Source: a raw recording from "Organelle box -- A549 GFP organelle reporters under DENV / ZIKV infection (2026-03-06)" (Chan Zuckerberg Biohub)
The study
Live A549 human lung adenocarcinoma cells, each well carrying one GFP-tagged organelle marker, were imaged in 3D every 6 h on a spinning-disk confocal, in two uninfected wells, a Dengue-infected well and a Zika-infected well per marker. The collection allows organelles to be compared across these conditions.

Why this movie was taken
It is one of 18 uninfected control fields with this marker (wells A1 and B1); this one is from well B1. Left: GFP-tagged MAP4, a microtubule marker, as a maximum projection that may not span the cells' whole depth, shown with gamma 0.7; the brightest parts can saturate. Right: label-free phase of the same field, one plane. There are only 4 frames, at 0, 6, 12 and 18 h after the first; 0.353 µm per pixel. The archive says only that filming began a few hours after virus was added to the infected wells. Cells can move, divide or detach unseen between frames. There is no nuclear or infection channel, and no correction for bleaching, drift or focus. Fields of one well may overlap and are not independent replicates. Nobody chose this field for what it shows.

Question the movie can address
What do the MAP4 signal, cell shape and cell arrangement look like over 18 h without virus, as a baseline for the infected wells?

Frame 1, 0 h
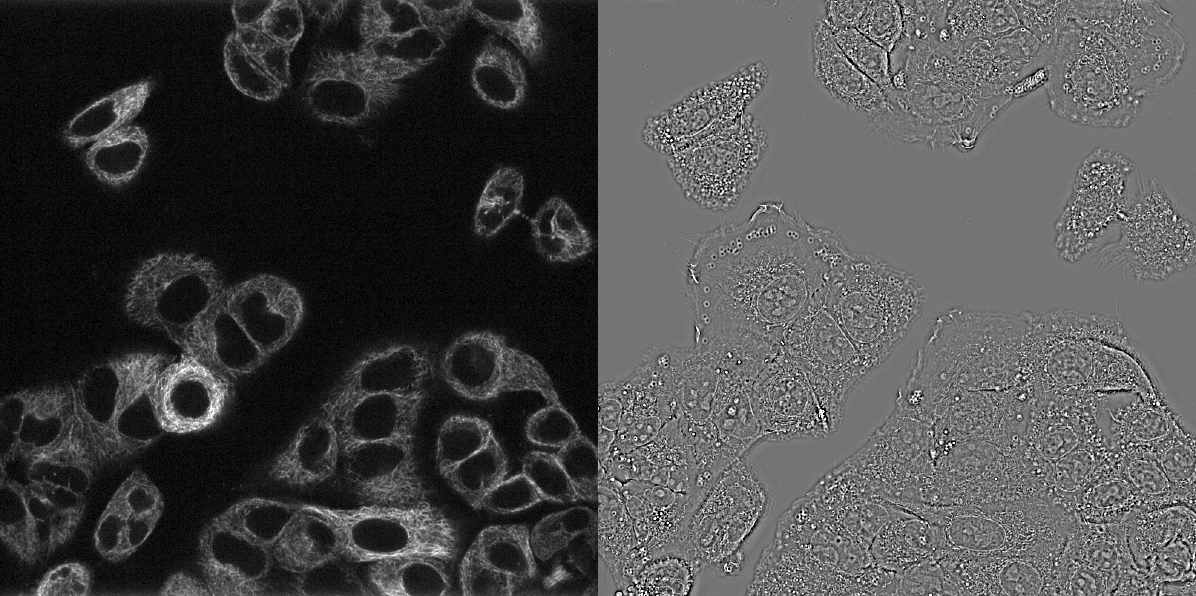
These A549 cells, a lung carcinoma line of epithelial origin, grow as flat islands, each cell built around a microtubule network that positions organelles, carries vesicle traffic and becomes the spindle at division. MAP4 binds along the microtubule lattice and helps stabilise it, so MAP4-GFP reports the polymer plus any unbound protein. Zika infection can gather tubulin into a cage around the nucleus in some cell lines, though not in all (PMC10766649); this uninfected well shows how much the network changes through growth, movement and division alone.

At the start most cells are in interphase: fine, curving filaments surround nuclei that exclude MAP4. In the large island, one barrel of parallel filaments about 9 µm long, next to a cell with raised margins in phase, may be a spindle or an anaphase midzone, or just a bundle at a cell edge. Two small cells joined by a thin MAP4-positive bridge are probably daughters finishing cytokinesis; the fibres around one may be retraction fibres left by rounding.

Islands have free edges facing bare substrate. At one, phase shows a broad lamella reaching well beyond the MAP4 filaments, probably an actin-rich margin with few microtubules, though the projection may miss its thinnest layer.

Healthy-well variation is already wide. One cell has a dense, bright microtubule ring, from higher expression or a thicker body, and others have indented or multiple MAP4-free compartments, perhaps lobed or multiple nuclei; an isolated cell in the channel has three. Such shapes alone therefore cannot signal infection.

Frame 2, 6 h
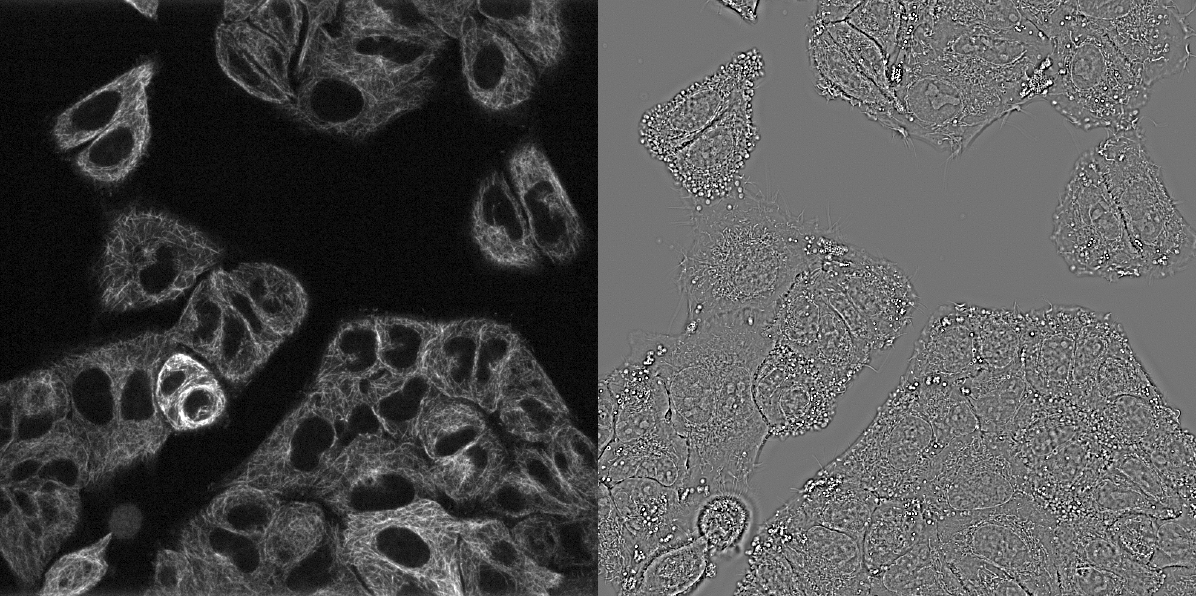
Over six hours these uninfected cells divide, spread and pack more tightly, and cell cover rises from about 70% to 76% of the field. On the middle island, two adjoining cells with one nucleus each now give way to about four smaller MAP4-free compartments separated by bright filament boundaries, probably because both divided unseen. Mirror-image pairs of indented nuclei along the free edge of the large island look like recent daughters too. The two cells once linked by a bridge now lie broad and side by side without it, which supports daughters finishing cytokinesis and respreading.

The brightest cell's place holds two MAP4-free compartments within similarly bright polymer: two daughters sharing high expression, or one cell wrapped around another, since one compartment sits in a complete filament ring with a crescent beside it.

MAP4 filaments reach closer to the island margins, into territory that phase already showed as lamella. Microtubules may have grown into these sheets, but MAP4 fills far more new area than the cells gained, and phase granules also change appearance, so a shift in focal depth probably contributes.

The isolated cell with three compartments is gone from the channel. Near its place sits a rounded cell, about 15 µm across, with dim, diffuse MAP4 and no resolved filaments or spindle. It may be that cell entering mitosis, dying or detaching; its height may put any spindle outside the projection. Rounding alone is therefore not evidence of viral damage.

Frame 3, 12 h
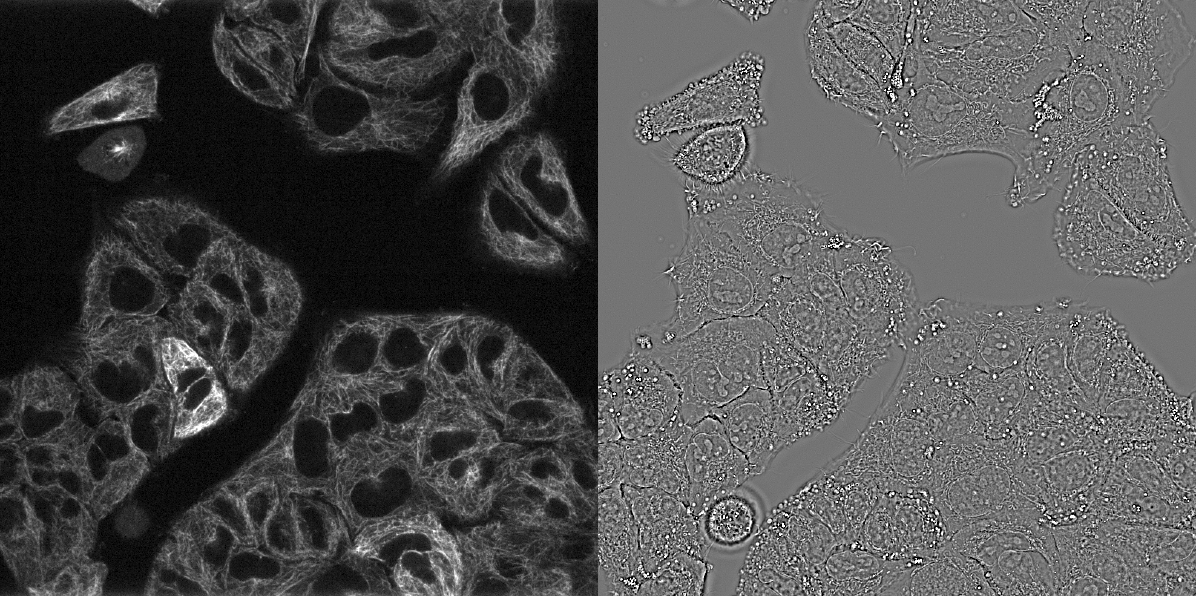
Growth and spreading continue in this uninfected well, and one cell now appears to be dividing. In the isolated pair, one partner has rounded and lost its interphase array; its MAP4 is diffuse except for a bright focus with radiating fibres, probably a spindle pole or a spindle seen end-on in early mitosis. In other cells, the cyclin B kinase Cdk1 phosphorylates MAP4 in mitosis (PMC7479186), which is thought to weaken microtubule binding and could add to this haze. Its neighbour keeps filaments but has narrowed.

The rounded cell in the channel remains dim and spindle-free, at nearly the same spot and size. If it is the same cell, six hours exceeds a usual mitosis, making death, detachment or mitotic arrest more likely. The brightest pair now lies back to back across a clear boundary, strengthening the reading of two daughters.

Filaments now fill the notch in the middle island, where phase had already shown thin, nearly featureless cytoplasm; a cell with a large nucleus now lies beside it, and phase shows a sharp cell border. The body and microtubules of a cell have therefore moved into ground that a lamella already covered. Phase likewise shows this island's margin meeting the large island while MAP4 filaments stop short, so thin lamellae probably make contact first. Another cell extends a tapered process filled with aligned microtubules, consistent with polarised migration.

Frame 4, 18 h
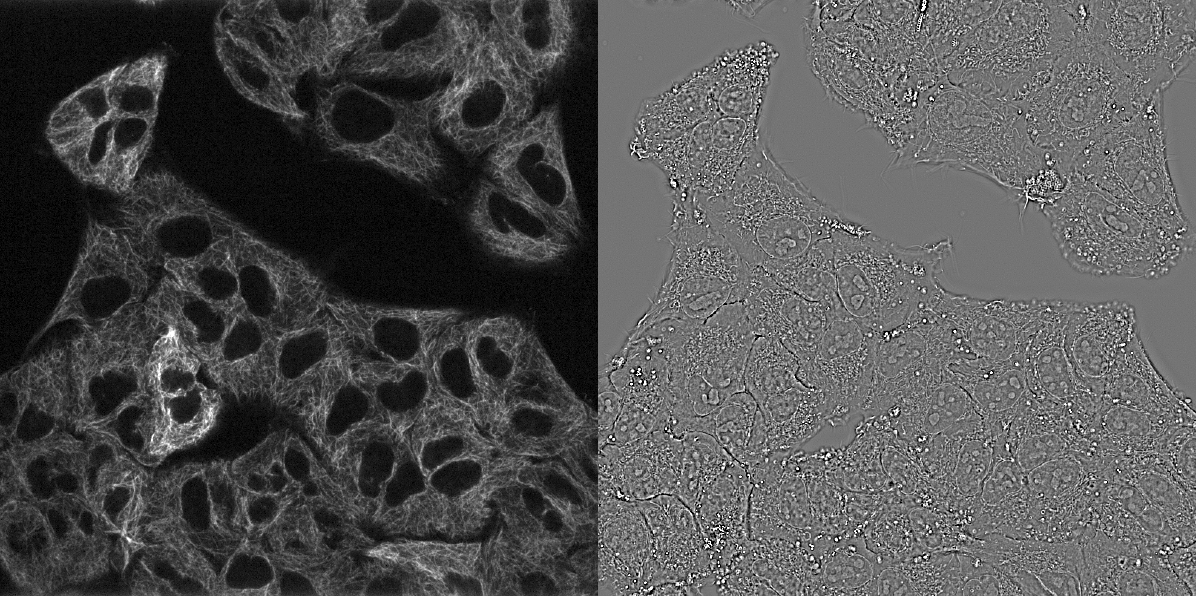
The middle and large uninfected islands have fused into one sheet, as cells spread across the channel and joined along most of its length. The remaining gap is about 60 µm² in phase but nearly 300 µm² in MAP4, with splayed filaments pointing into it, again consistent with thin lamellae advancing ahead of most microtubules. The isolated pair's patch now meets this sheet, while a bare band still separates most of it from the upper island.

The rounded cell with the radiating focus is gone. The whole patch that it shared with its partner is now flat, with dense interphase-like filaments around four MAP4-free compartments, several with clear nuclear outlines in phase. Division of the rounded cell would account for three nuclei, so the simplest reading is that both partners divided and respread; a lobed or binucleate cell is not excluded.

The dim rounded cell is also gone, and a cell with thick, converging bundles lies near its place. It may have respread, detached or been covered, so my leaning towards death, detachment or arrest is unproven. The brightest pair now shares continuous polymer along one flank, with only a partial boundary, so a binucleate cell is again plausible.

The baseline is thus persistent filamentous networks amid division, rounding, irregular compartments and island fusion, all without virus.

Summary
In these uninfected A549 cells, MAP4-GFP reports interphase microtubule arrays that surround MAP4-free nuclei and extend into spreading margins. Cell cover rises from about 70% of the field at 0 h to 84% at 18 h. At 0 h two cells share a thin MAP4-positive bridge, and one short barrel of filaments may be a spindle or midzone. By 6 h the bridged pair lies broad and side by side, consistent with completed cytokinesis, and two cells of the middle island appear to have become four.

At 12 h one partner of the isolated pair has rounded; its MAP4 is diffuse around a radiating focus, probably a spindle pole or a spindle seen end-on. By 18 h the pair's patch is flat and filamentous around four MAP4-free compartments, as expected if both partners divided, though neither anaphase nor cytokinesis was seen. A dim, rounded cell in the channel at 6 and 12 h, near where a cell with three compartments lay at 0 h, is no longer visible at 18 h, fate unknown.

Spreading joins the middle and large islands, first by a thin phase-visible margin at 12 h, then along most of the channel by 18 h. The right-hand pair also comes to adjoin the upper island.

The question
The movie answers this partly. All four frames show persistent filamentous MAP4 in most cells, with wide differences in brightness, fibre density and nuclear outline. Arrangement is the clearest result: the middle and large islands become one sheet by 18 h, while a bare band still separates most of it from the upper island. The frames at 6 and 12 h show that rounding and loss of visible filaments occur without virus, so neither alone indicates infection. In another uninfected field of this well, a similar dim sphere at 0 h gives way to a cluster of apoptotic-looking fragments at 6 h, so death is also part of the baseline.

One field cannot give the range of normal variation or rates of division and death. Six-hour gaps hide cell identities, and projection depth, focus and saturation limit comparison of MAP4 levels; the MAP4-positive share of cell area jumps most between 0 and 6 h, partly perhaps from focus. Infected wells need matching by time and cell density.

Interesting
1. Thin lamellae precede most filaments at free edges (0 h), in the middle island's notch (cytoplasm in phase by 0 h, filaments only by 12 h) and at the closing channel (12 and 18 h). Actin may drive advance before microtubules and cell bodies fill in. Moderately sure, because the projection may miss thin layers. Test with actin and tubulin labels, full-depth stacks and minute-scale imaging.

2. The brightest cell has one MAP4-free compartment at 0 h, two at 6 h, an apparent boundary at 12 h and partly continuous polymer at 18 h. It could be two daughters, a binucleate cell after failed cytokinesis, or at 6 h one cell wrapped around another; excess MAP4 might contribute. Low confidence. Test with nuclear and membrane labels, comparing division outcomes across expression levels and with untagged cells.

3. Refractile granules crowd the margins of edge cells and the isolated pair at 6 h, about twice as dense there as in island interiors, but are evenly spread by 18 h. They may be lipid droplets, endolysosomes or lamellar bodies positioned by edge state; their identity is unknown, and single-plane focus affects which are seen. Test with lipid and lysosome dyes, and nocodazole; droplets would matter because flaviviruses exploit lipid metabolism.

